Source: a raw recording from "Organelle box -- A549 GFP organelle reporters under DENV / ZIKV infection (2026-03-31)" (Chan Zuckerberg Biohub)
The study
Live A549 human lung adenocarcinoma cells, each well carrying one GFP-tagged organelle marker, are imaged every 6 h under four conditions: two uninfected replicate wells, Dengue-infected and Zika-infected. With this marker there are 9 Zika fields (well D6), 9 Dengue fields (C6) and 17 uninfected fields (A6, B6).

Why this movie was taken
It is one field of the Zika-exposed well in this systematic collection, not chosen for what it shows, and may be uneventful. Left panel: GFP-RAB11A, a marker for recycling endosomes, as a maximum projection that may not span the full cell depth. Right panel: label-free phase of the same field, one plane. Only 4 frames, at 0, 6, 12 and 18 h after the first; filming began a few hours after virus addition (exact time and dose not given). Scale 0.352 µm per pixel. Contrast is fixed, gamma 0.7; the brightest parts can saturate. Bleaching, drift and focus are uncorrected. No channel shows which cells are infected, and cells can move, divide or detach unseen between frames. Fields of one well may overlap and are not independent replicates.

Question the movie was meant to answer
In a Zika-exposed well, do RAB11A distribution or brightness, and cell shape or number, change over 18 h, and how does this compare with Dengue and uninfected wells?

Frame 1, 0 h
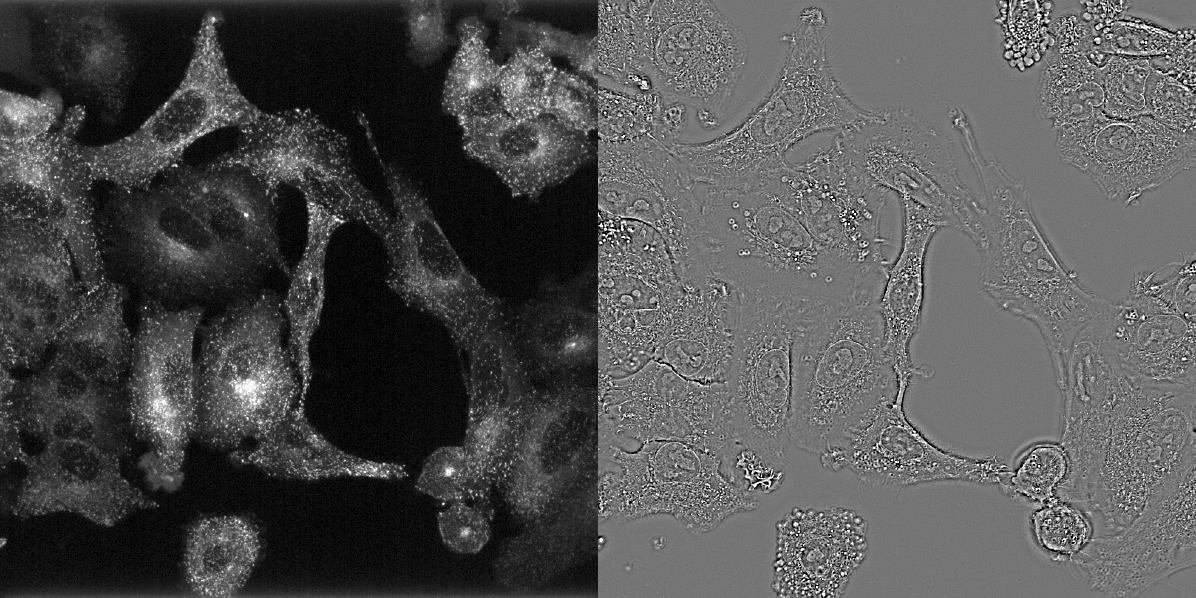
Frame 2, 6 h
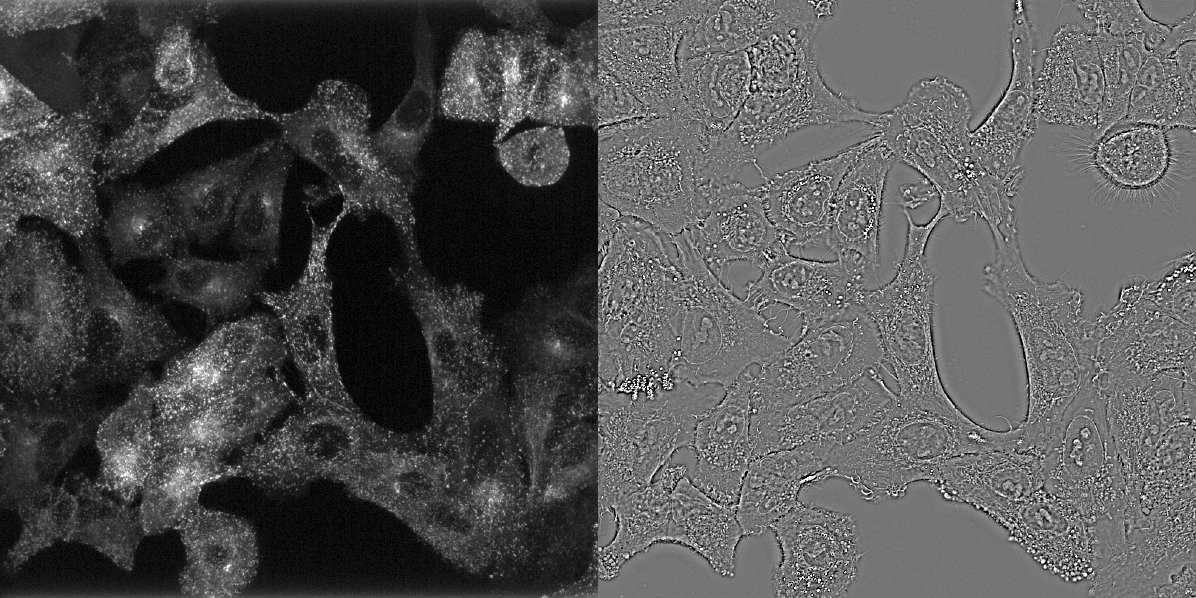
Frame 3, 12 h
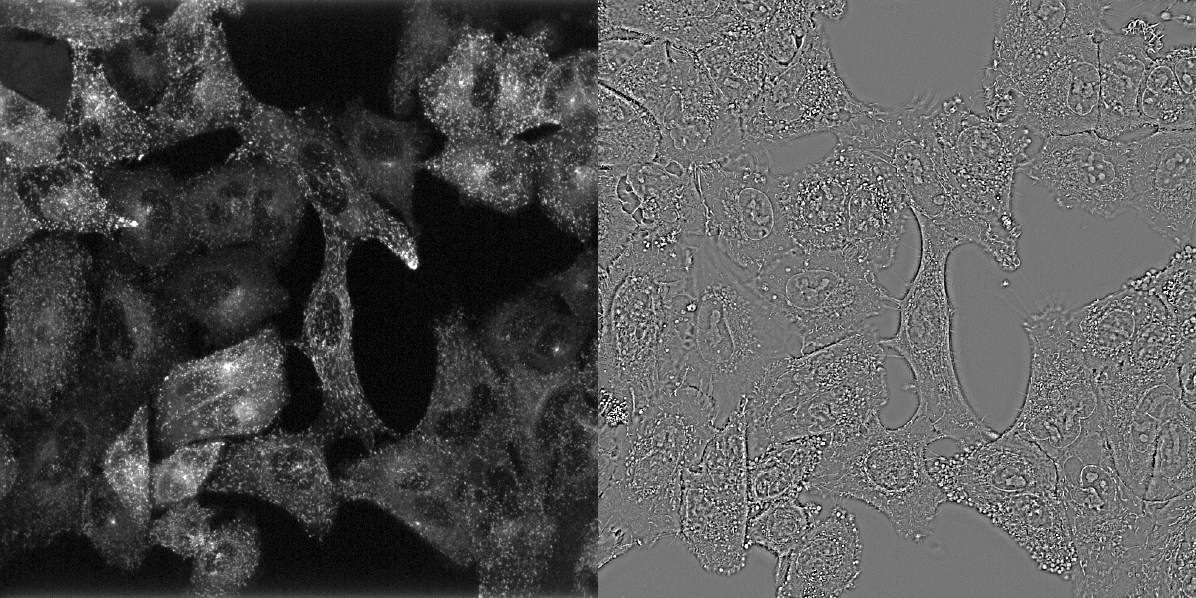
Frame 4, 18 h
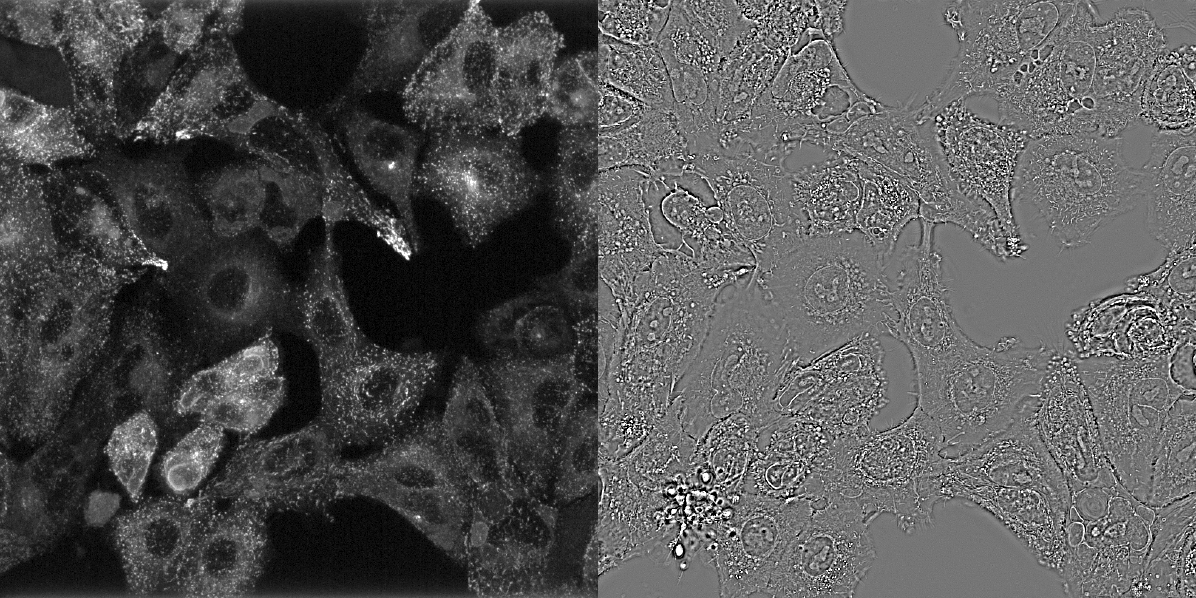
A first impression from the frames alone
RAB11A-positive curved outlines enclose round or elongated regions as cells contract. Seen: a faint rim in the smallest cell at 12 h becomes a sharp closed outline at 18 h, and the larger pair also gains curved outlines. The region inside the most complete outline is about as bright as the cytoplasm, unlike the dark nuclei of neighbours. Recycling endosomes are normally puncta or tubules, so a smooth continuous RAB11A outline is unexpected. Inference, competing: RAB11A on a large vacuole or infolded plasma membrane; one cell inside another (entosis); thick cytoplasm over a folded nucleus in the projection; or a rim around a Zika replication zone, since flaviviruses are known from other work to form perinuclear factories that can indent the nucleus. Nothing here shows which cells are infected.

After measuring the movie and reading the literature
One smooth RAB11A outline, probably around a nucleus
In one shrinking cell of a Zika-exposed well, a green marker that normally appears as dots forms a smooth closed outline, probably at the edge of a folded nucleus; this could come from flattening the image stack, was not seen in 12 compact or bright cells checked elsewhere, and has rougher relatives in one Dengue field.

One cell in one of six movies shows a smooth closed RAB11A outline. The tests that would explain it cannot be run here: there is no DNA, membrane, viral or death marker and there are no single GFP planes. One test that could be run, phase contrast along the whole contour, failed for this cell at both 12 h (24 against a null of 26) and 18 h (29 against 32).

RAB11A marks recycling endosomes, seen in most cells here as scattered dots and a bright patch. In the smallest cell of a contracting group the outline is faint at 12 h and closed at 18 h, exceeding its inside by more than 15% over 99% of the circumference. It is the smoothest of ten outlines traced. The neighbouring pair has a partial arc and an elongated loop. Saturation is negligible.

At the same place phase shows a sharply bordered, structured body with a curved internal line, and a similar body at 12 h. GFP and phase edges agree at 46% of angles, against at most 32% after rotation, and the pair's arc passes the contour test. I favour a folded nucleus, at about 65%; that it is the nucleus is inferred. The cell shrinks from 502 to 420 µm² while total GFP changes by about 5%, so no added signal is needed. The interior brightness is not telling: a nuclear area in this bright group was already as bright as its cytoplasm at 0 h.

The maximum projection could have made this rim, which is 1.6 µm wide: cytoplasm pressed round a nucleus would look so. Recruitment to the nuclear envelope is untested, and the phase fold carries no GFP line. Contraction alone is insufficient: 0 of 12 hand-picked compact or bright cells elsewhere, seven of them uninfected, had it.

Against any Zika-specific reading, a Dengue field has rings at 6 and 18 h that are dimmer and rougher but of equal or higher relative contrast, the later one as complete (88% against 86% above both sides). The choice of cells was not blind, my detectors gave many false hits, and no frequency by condition follows.

The nearest paper opened describes a toroidal Zika viroplasm beside a bean-like nucleus. Here the GFP surrounds the whole body, and infection is unknown. Left as new is one RAB11A outline of unknown cause; neither the record nor searches found it reported. The archive's z-planes and predicted nucleus channel would decide.

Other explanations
(a) Rim round a Zika replication compartment indenting the nucleus, about 12%. SEEN, for: a curved line divides the body in phase; ZIKV makes a toroidal viroplasm beside a bean-like nucleus by 24 h. Against: GFP surrounds the whole body, not one lobe; near-complete rings, though rougher, also occur in Dengue, so Zika specificity is unsupported. Untested: infection. (b) Large vacuole or infolded plasma membrane, about 12% for the main outline and the leading idea for the elongated loop. For: the contour-wide phase test for the nucleus-like edge failed. Against: the phase interior of the main body is structured. (c) Entosis, about 5%. Against: no second nucleus or crescent host nucleus could be established. (d) Noise, saturation or display alone, under 3%: present in two frames, structure in phase, <0.07% saturated. Cross-cutting and not exclusive of the nuclear reading: real RAB11A recruitment to the nuclear envelope/ER, about 15%. For: lowest roughness of 10 outlines. Against: no GFP line on the fold. The maximum projection could have produced the outline; the phase is one plane and the GFP is projected, so edge coincidence is not proof of the same depth.

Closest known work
Nearest: PMC8699624 (opened, passages): ZIKV toroidal viroplasm with a bean-like nucleus at 24 h in SNB19 cells. Same: rounded perinuclear body and nuclear distortion. Differs: fixed, infected cells identified, ER and viral markers, not RAB11A. Left as new: only a smooth RAB11A outline in one live A549 cell of unknown infection status. PMC5915449 (opened, passages): ZIKV perinuclear factories from 12 h, later apoptosis in Vero 76; no RAB11A rim in passages read. PMC5680169 (opened, passages; abstract): tagged Rab11A in A549, Rab11 on remodelled ER in influenza; different virus, tubules rather than a ring. PMC10754076 (opened, passages): live ZIKV ER clusters converging beside the nucleus; not RAB11A. PMC4810254 (opened, passages): review, Rab11 in entry of some dengue strains and HCV egress; no rim in passages. PMC9124743 (opened, passages): coronavirus compacts the pericentrosomal Rab11 compartment; not described as a nuclear ring in passages. PMC13288479 (not opened; search opening): ZIKV vesicles cluster on one side of the nucleus, including A549.

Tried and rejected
Ridge-length detector: top hits were image-border artefacts; its counts are not used. Closed-ring detector: target first in its own frame and fourth of 360 after coverage weighting, but ranked below a GFP-bright cell tip and the Dengue 18 h ring, and most other top hits were puncta or cell edges by eye; it gives no frequency. The weighting and the comparison cells were chosen after seeing the target. Folder other10 was on disk without my opening it; it entered a check but was left out of a check and all conclusions because its identity was not given. Some control centres in a check were off the nucleus and the tracer followed weak edges, so neither the roughness background nor the contour-wide phase test is well calibrated. An earlier description of the Dengue rims as simply 'weaker' was withdrawn: they are dimmer and rougher but equal or higher in relative contrast, and one is as complete. The elongated loop as an empty gap was rejected: interior 47 against 3. The search covers titles and abstracts and papers were read as passages, so 'not found' is weak.

